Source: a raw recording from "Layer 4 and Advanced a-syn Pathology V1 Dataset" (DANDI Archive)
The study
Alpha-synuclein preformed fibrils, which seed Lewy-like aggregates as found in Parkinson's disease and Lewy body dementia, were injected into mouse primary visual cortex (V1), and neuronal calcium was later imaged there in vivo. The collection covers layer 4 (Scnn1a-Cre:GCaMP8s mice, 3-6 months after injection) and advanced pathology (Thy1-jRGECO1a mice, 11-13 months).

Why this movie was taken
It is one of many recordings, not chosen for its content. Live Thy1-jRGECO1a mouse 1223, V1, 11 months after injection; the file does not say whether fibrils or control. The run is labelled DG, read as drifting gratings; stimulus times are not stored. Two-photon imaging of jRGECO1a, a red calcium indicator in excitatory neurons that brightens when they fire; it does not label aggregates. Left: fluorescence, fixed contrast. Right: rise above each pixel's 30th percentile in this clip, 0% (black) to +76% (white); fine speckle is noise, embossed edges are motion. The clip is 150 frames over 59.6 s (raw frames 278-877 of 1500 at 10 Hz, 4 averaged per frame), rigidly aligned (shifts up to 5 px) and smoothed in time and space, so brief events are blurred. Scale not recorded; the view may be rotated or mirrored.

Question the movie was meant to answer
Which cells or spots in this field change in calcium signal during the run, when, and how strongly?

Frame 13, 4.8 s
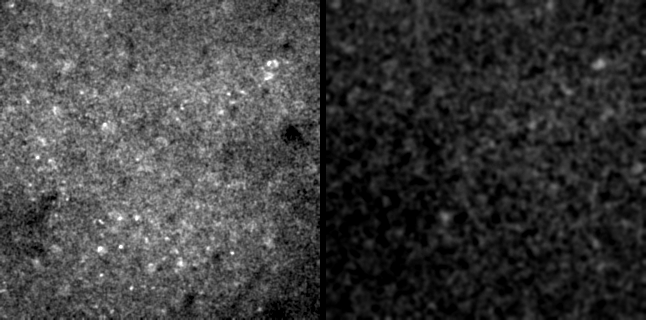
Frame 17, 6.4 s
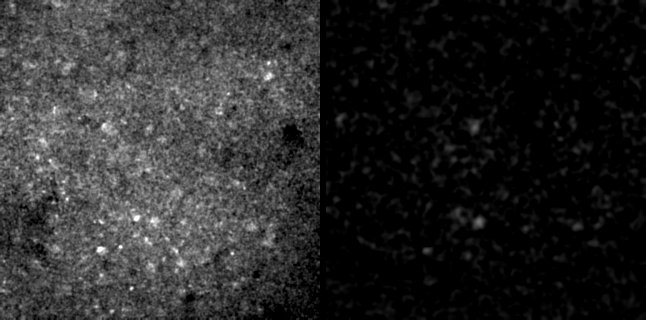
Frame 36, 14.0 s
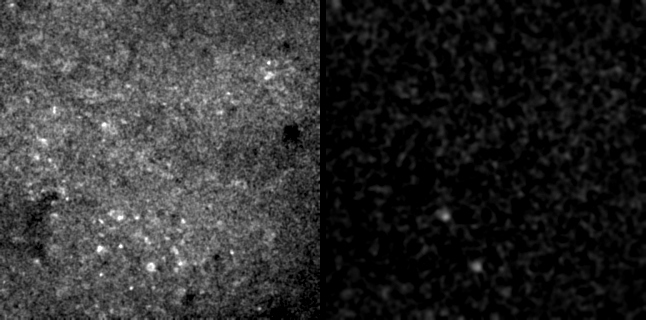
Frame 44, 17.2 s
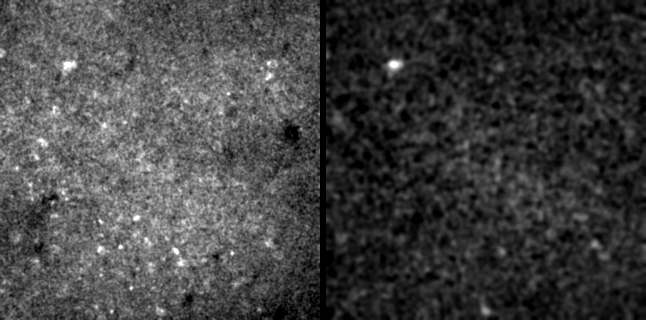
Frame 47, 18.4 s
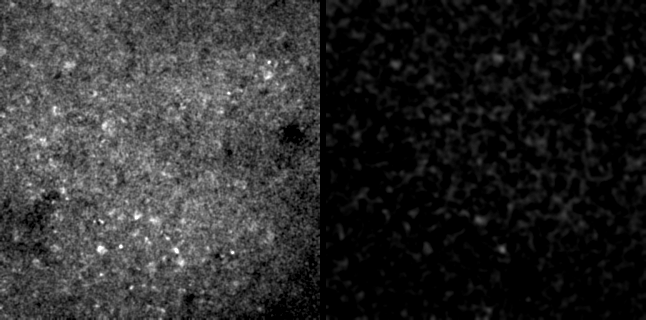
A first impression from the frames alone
Upper-right cluster rises at about every fourth swell, near 5, 21, 37 and 53 s. Seen: the cluster is the clearest rise at 4.8 s, is strong at 21.2 s and again at 36.8-37.2 s. At 52.4-52.8 s the diffuse swell is strongest at upper right with weak patches there. These times are about 16 s apart, or four of the four-second cycles, and the swells near 21, 37 and 53 s are larger than most. Inference: a repeating stimulus sequence, with the same or opposite direction returning every 16 s, would give a tuned cell and tuned local neuropil this pattern. Weak points: the last event is faint, the cluster also rises at 32.0-32.8 s, and the large 56.8 s swell is off this schedule. Only four repeats fit in the clip.

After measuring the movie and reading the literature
Visual neuron's apparent sixteen-second rhythm is unproven
A bright neuron in a mouse's visual cortex flashed in all four of the predicted 16-second slots, but also in four of the eleven other slots, so one minute of recording cannot show whether the rhythm is real.

First, what was not possible: stimulus logs are not stored and the full raw run was unavailable, so the 16 s stimulus explanation is untested. The excerpt holds fewer than four full periods, so it could itself produce a chance rhythm. Four-frame averaging and smoothing could not.

The upper-right cluster is a ring-shaped soma beside a static dot, with a lower cell below; only the soma clearly fires. It exceeds control-site noise in 8 of 15 four-second cycles: 4 of 4 that the first reader named, and 4 of 11 others (p = 0.051). The four named rises are real: 32, 44, 55 and 23% after surround subtraction. But 32.4 s (43%) matches the second and beats the first and last. Shifts stay under half a pixel, although the image match falls and the dot dims around and after 53 s, making that event the least secure. Display clipping underestimates the responses at 21 and 37 s.

The evidence on rhythm is divided. Folding at 16 s gives p = 0.006-0.063 with no surround subtraction, 0.014-0.10 at the usual 0.7 coefficient, 0.023-0.13 with full subtraction, and 0.34-0.50 with whole-field regression. The claimed phase is always the strongest of four under surround subtraction, which favours the reader. Against this, period and phase were picked by eye, cycle size follows the whole field (r = 0.62), and only 5 of 150 active sites show a 16 s pattern, fewer than chance predicts.

The neuropil claim depends on the measure. Upper-right minus rest gives p = 0.001-0.004 for cycle maxima, best of nine regions, falling to 0.04-0.08 after regression; cycle means show nothing (p = 0.63-0.80).

The 4 s cycle is firm: strong here and in 3 of 4 other grating runs, weak in one, absent in the spontaneous run. That it is the stimulus period is inference. No other grating run shows a 16 s population repeat, but synthetic 16 s cells showed that the related fold test has low power. Two scattered regional hits in other runs are uncorrected.

Best reading, about 60%: a responsive soma with variable answers, boosted by shared swells, with a spacing chosen after the fact. Tuning to a fixed stimulus order remains possible at about 25%. The nearest opened paper, PMC6181368, already shows grating responses with preferred directions in this line; coherent grating-driven neuropil (PMC5519560) and running gain (PMC5030095) are also published. Only an unproven spacing in one cell would be new.

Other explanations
1. Orientation-tuned cell in a fixed direction order returning every 16 s. For: 4 of 4 scheduled cycles, claimed phase always highest, upper-right neuropil maxima. Against: 32.4 s response as large as scheduled ones, weak 53.2 s response, no population repeat. That population test is weak: synthetic 16 s cells at about 20% of sites and full ring-like size reached only p = 0.04-0.11. About 25%.
2. Tuned cell with randomised direction order. For: graded, cycle-locked responses. Against: nothing measured; without logs it overlaps the best explanation. About 10% as sole cause.
3. Locomotion or arousal with a 16 s rhythm. For: field-wide swells; image match dips at 37-40 and 53-57 s. Against: whole-field swell size has no significant 16 s pattern (p = 0.17). No behaviour recorded. About 3%.
4. Motion or focus artefact. Against: residual shifts below 0.5 px at the events. For: image match falls to 0.64-0.74 at 53-57 s and the static dot dims by up to 0.27 from 54 s, so 53 s is the least secure event. About 2% for all four.

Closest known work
Nearest: PMC6181368 (opened at passages). Thy1-jRGECO1a V1 cells shown gratings in 8 directions, with direction-preferring responses and single trials. Same line, area and stimulus type; differs in known stimuli and no alpha-synuclein. Left as new: nothing beyond an unproven 16 s spacing in one cell.
PMC5519560 (opened at passages): grating-driven V1 neuropil, coherent over at least 200 um yet able to discriminate perpendicular gratings. Resembles the swells here; OGB and GCaMP6s, known stimuli.
PMC5030095 (opened at passages): running raises excitatory responses to gratings. Running is not recorded here.
PMC8643497 (opened at passages): hyperactivity after striatal alpha-synuclein fibril seeding; somatosensory cortex, response to whisking.

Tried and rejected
The decisive tests, stimulus logs and folding the whole 1500-frame raw run, could not be run: only this 60 s clip, under four 16 s periods, was available.
Similarity of 150-site patterns between cycles: only adjacent cycles are raised in most runs. A 32 s repeat in one run of mouse 1169 (p = 0.006) vanished after per-cycle baseline subtraction (p = 0.40).
A 4x4 regional fold gave scattered hits, none consistent across runs; in the main run it included a 32 s effect under one of two metrics (p = 0.014), uncorrected for many periods and not pursued.
A draft reading that regional regression simply removes the upper-right effect was dropped: that grid used another region and metric, and a check shows that the effect is weakened and metric-dependent.
Averaging four frames and smoothing over neighbouring frames could blur or merge brief events but cannot create a 16 s spacing. Excerpting could: so few periods allow a chance rhythm. Traces used the left panel, so the right panel's baseline is not a cause.

